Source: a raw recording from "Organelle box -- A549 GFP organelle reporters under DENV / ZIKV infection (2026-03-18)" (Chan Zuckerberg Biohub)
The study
Live A549 human lung adenocarcinoma cells, each well carrying one GFP-tagged organelle marker, were imaged in 3D every 6 h on a spinning-disk confocal, in two uninfected wells, a Dengue virus well and a Zika virus well. The collection pairs organelle reporters with label-free phase over an infection time course.

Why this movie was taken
It is one of 9 fields of the Zika virus well (D4) with this marker; it was not chosen for what it shows and may be uneventful. Left: GFP-tagged ATG101, a marker for autophagosome formation sites (maximum projection that may not span the cells' whole depth; reduced in size, gamma 0.7, fixed contrast, brightest parts can saturate). Right: label-free phase, one plane, reconstructed from brightfield. Scale 0.353 µm per pixel. Only 4 frames, at 0, 6, 12 and 18 h after the first; filming began a few hours after virus was added, exact delay and dose not given. No channel reports which cells are infected. Cells can move, divide or detach unseen between frames. Bleaching, drift and focus are uncorrected. Fields of one well may overlap and are not independent replicates.

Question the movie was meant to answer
Over 18 h in a Zika-virus-treated well, what happens, if anything, to the ATG101 signal and to the cells' shape and number, and does it differ from uninfected and Dengue wells?

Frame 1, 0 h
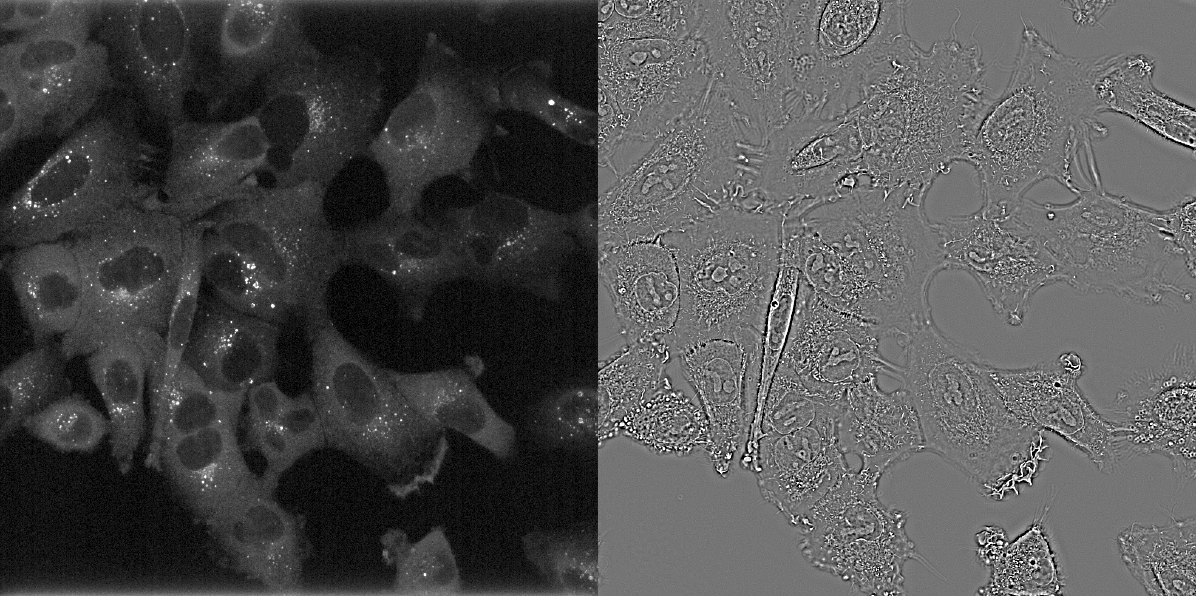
These A549 lung carcinoma cells carry GFP-tagged ATG101, which works with ULK1, ATG13 and FIP200 in the complex that starts autophagy. From other work, most of this complex waits in the cytosol; when nutrient signalling through mTORC1 falls or stress rises, it gathers briefly on ER-associated sites where a phagophore will form. Zika virus remodels the same ER into replication compartments, and in other cell types it has been reported to stimulate autophagy while blocking ER-phagy. The experiment asks whether these initiation sites change as infection proceeds, and whether the cells survive.

A few hours after virus addition, the cells look largely healthy: they are flat, spread and joined in a patchy sheet, with distinct nuclei and nucleoli in phase. ATG101 is mostly diffuse in the cytoplasm and weaker in nuclei, while puncta cluster beside many nuclei. Their load varies from a fine cluster in one cell to a few large, very bright bodies in neighbours. The fine dots fit basal initiation sites; the large bodies could be tag aggregates, lysosomal material or autofluorescence. A spindle-shaped cell and a few with blebs or ruffled edges show ordinary variation or stress. Nothing here identifies infected cells, so this frame serves as an early reference, not an uninfected baseline.

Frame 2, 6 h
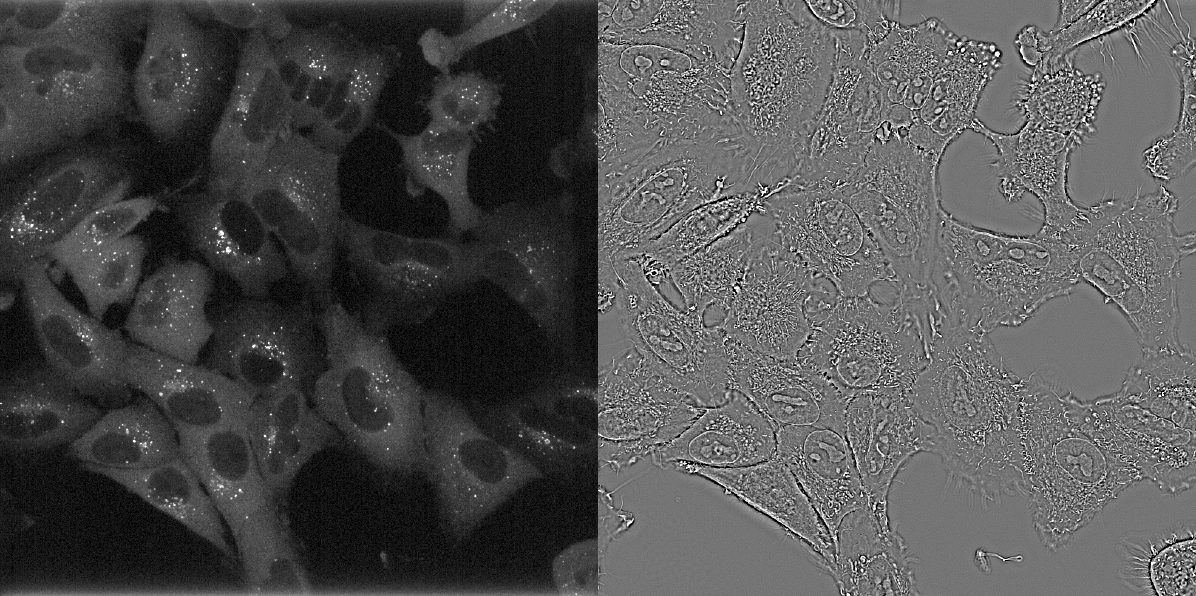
The sheet rearranges and spreads over these 6 h without widespread cell loss: cells now cover about 86% of the field, against about 81% at the start. ATG101 shows no uniform shift from cytosol to puncta. Most cells keep a diffuse pool with dots beside the nucleus. A cell near the centre, apparently the same one as before, still holds large bright bodies, though its nucleus and neighbours have moved. In other work, ATG13 sites become open phagophores within about 5 minutes [PMC9562894], so bodies present at both times fit aggregates or lysosomal material better, although they could have been replaced unseen.

A few compact cells to the left have a brighter diffuse pool and scattered dots, perhaps because they are thicker or recently divided. Toward the upper edge, one cell has a row of about five compartments that exclude ATG101. Phase shows nucleoli in most of them, so this is a multinucleate or strongly lobed cell, not a vacuolated one; failed division is a likely origin. Its margin is blebbed, and cells nearby are narrow and spiky, suggesting retraction or stress. Without an infection marker, none of this can be assigned to the virus.

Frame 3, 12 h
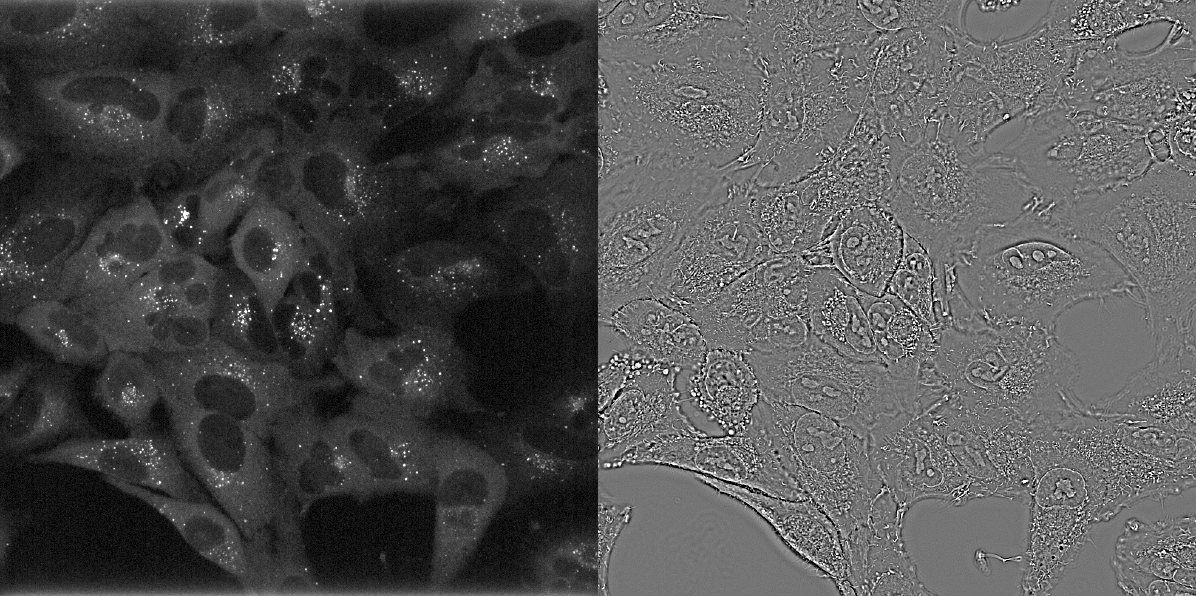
The cells close much of their open space over this interval, raising cover to about 93% of the field: broad, thin cells now fill most of the upper right gap, while the lower gaps persist. Spreading and migration, probably with some division, outweigh any loss here. The narrow, spiky cells seen there at 6 h are no longer recognisable; they may have spread, moved or detached, and the frames cannot say which.

ATG101 keeps its diffuse pool, but bright puncta become denser, from about 6.6 to 9.1 per 1000 µm² of cell cover. The rise is found both inside and outside the crowded central group, where several cells hold dense clusters. More initiation, slower turnover or arrival of puncta-rich cells would all fit. A very bright clump nearby might be the earlier large bodies, again favouring stable material.

One cell left of centre has several ATG101-excluding compartments of unequal size. Nucleoli in the larger ones favour multiple nuclei, with micronuclei as a guess for the smaller ones; uninfected wells also contain cells with several unequal nuclei, so Zika is not needed to explain it. At the left edge, a rounded granular cell and a beaded margin suggest local stress, with no sign of widespread Zika killing.

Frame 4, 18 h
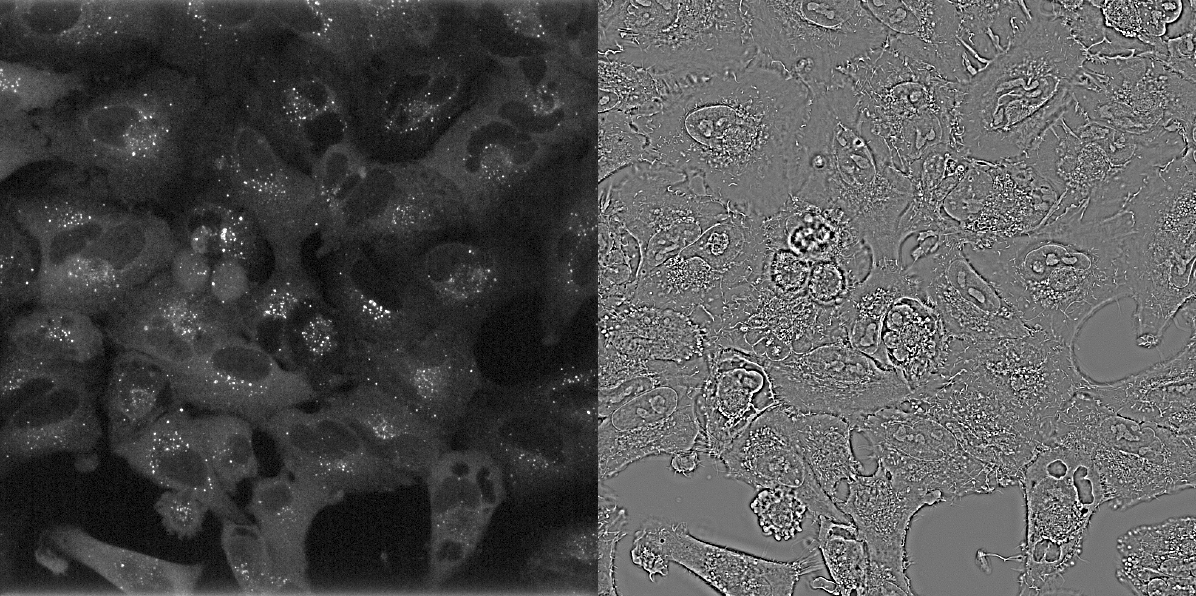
Several cells now look stressed, rounded or blebbing, although most of the sheet stays spread and cover still rises, to about 96%. ATG101 keeps its diffuse pool and juxtanuclear puncta; bright puncta stay near their 12 h density, so initiation sites do not build up further.

The clearest new sign is clear space in or around cells. At the lower right margin a cell, probably the one with a single nucleus and no such spaces at 12 h, has sharply bordered compartments darker in ATG101 than its nucleus. These fit swollen vacuoles. In other cells Zika drives ER-derived vacuolation before death [PMC6971992], but macropinocytosis or general stress could produce them too. Left of centre, another compact cell is half ringed by a clear, ATG101-poor crescent inside an outer wall, and a rounded punctate cell near the centre may be similar. One cell inside another, retraction from a neighbour or a large vacuole could each explain this.

Three compact round bodies sit beside the very bright ATG101 clump. Two, about 13 µm across with diffuse ATG101 and no evident nucleus, could be cells just out of division or pieces of a dying cell; the third, granular body looks more like degeneration. A blebbing, rounded cell at the lower gap may be dying or detaching. One other Zika field shows a similar crescent at 18 h, while three uninfected fields and one Dengue field do not. That is suggestive, but too few cells to blame Zika.

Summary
ATG101 works with ULK1, ATG13 and FIP200 to start autophagy. From other work, most of the complex waits in the cytosol and gathers for minutes at ER-associated sites where phagophores form, on the same membrane Zika remodels for replication. At 0 h these A549 cells form a patchy, mostly healthy sheet, with diffuse cytoplasmic ATG101 and puncta near many nuclei; puncta load differs greatly between neighbours. By 6 h the sheet has rearranged and spread a little, with some narrow or blebbed cells and one multinucleate or strongly lobed cell. By 12 h broad, thin cells cover most of the upper right gap, and bright puncta have become denser. At 18 h ATG101 keeps the same two pools and puncta density has levelled off, but local damage is clearer: one cell at the lower right margin is vacuolated, at least one compact cell is half ringed by a clear crescent, another cell at the lower gap is rounded and blebbing, and compact round bodies lie left of centre. Most cells remain spread. The puncta show where ATG101 accumulates, not how fast autophagy runs.

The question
Partly. Bright puncta rise from about 5.9 to 9.1 per 1000 µm² of cell cover by 12 h and are 8.5 at 18 h, but the share of ATG101 signal in spots stays near 5 to 7%, so there is no wholesale shift from cytosol to puncta. A second Zika field ends near where it began (4.4 to 4.7), and three uninfected fields and one Dengue field show no lasting rise, so this looks like a property of this field rather than a clear Zika effect. Cell cover climbs in every interval, from about 81% to 96%; a rough count by eye goes from about 30 to 40 cells, with migration into the field a possible contributor. All six fields gain cover, by 13 to 22 percentage points, so there is no loss or growth deficit here. Shape changes are local. Blebbed or rounded cells and cells with several nuclei also occur outside Zika wells, while clear crescents at 18 h were found only in the two Zika fields. One or two cells per field cannot establish a difference. Infected cells are unmarked, and it may be early: in one A549 study Zika damage was clearest 3 days after infection [PMC9431523].

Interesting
First, at 18 h the lower right cell contains sharp, phase-clear spaces that exclude ATG101, absent from its probable 12 h predecessor, and another cell is half ringed by a clear crescent. I am fairly sure the first are vacuoles, but unsure of the cause: ER-derived Zika vacuoles, macropinosomes or stress. The crescent could instead be one cell inside another, as in entosis, where a vacuole surrounds the inner cell and the host nucleus becomes crescent-shaped [PMC7563411]. Envelope or NS3 staining with ER, dextran and membrane markers, in 3D, would separate these.

Second, a central cell keeps large, bright ATG101 bodies at 0 and 6 h, perhaps matching the bright clump at 12 and 18 h. Stable aggregates or lysosomal material are likelier than initiation sites; confidence is moderate, since identity across gaps is uncertain. Large bright bodies also occur in uninfected cells, so infection is not required. Minute-scale imaging, photobleaching, LAMP1 and FIP200 staining, and untagged cells to check autofluorescence would test this.

Third, some cells have several unequal nuclei, near the upper edge at 6 h and left of centre at 12 h. Uninfected wells contain such cells too, so faulty division that is ordinary in this line is the simplest reading. A DNA dye with frequent imaging, compared across wells, would show their origin.

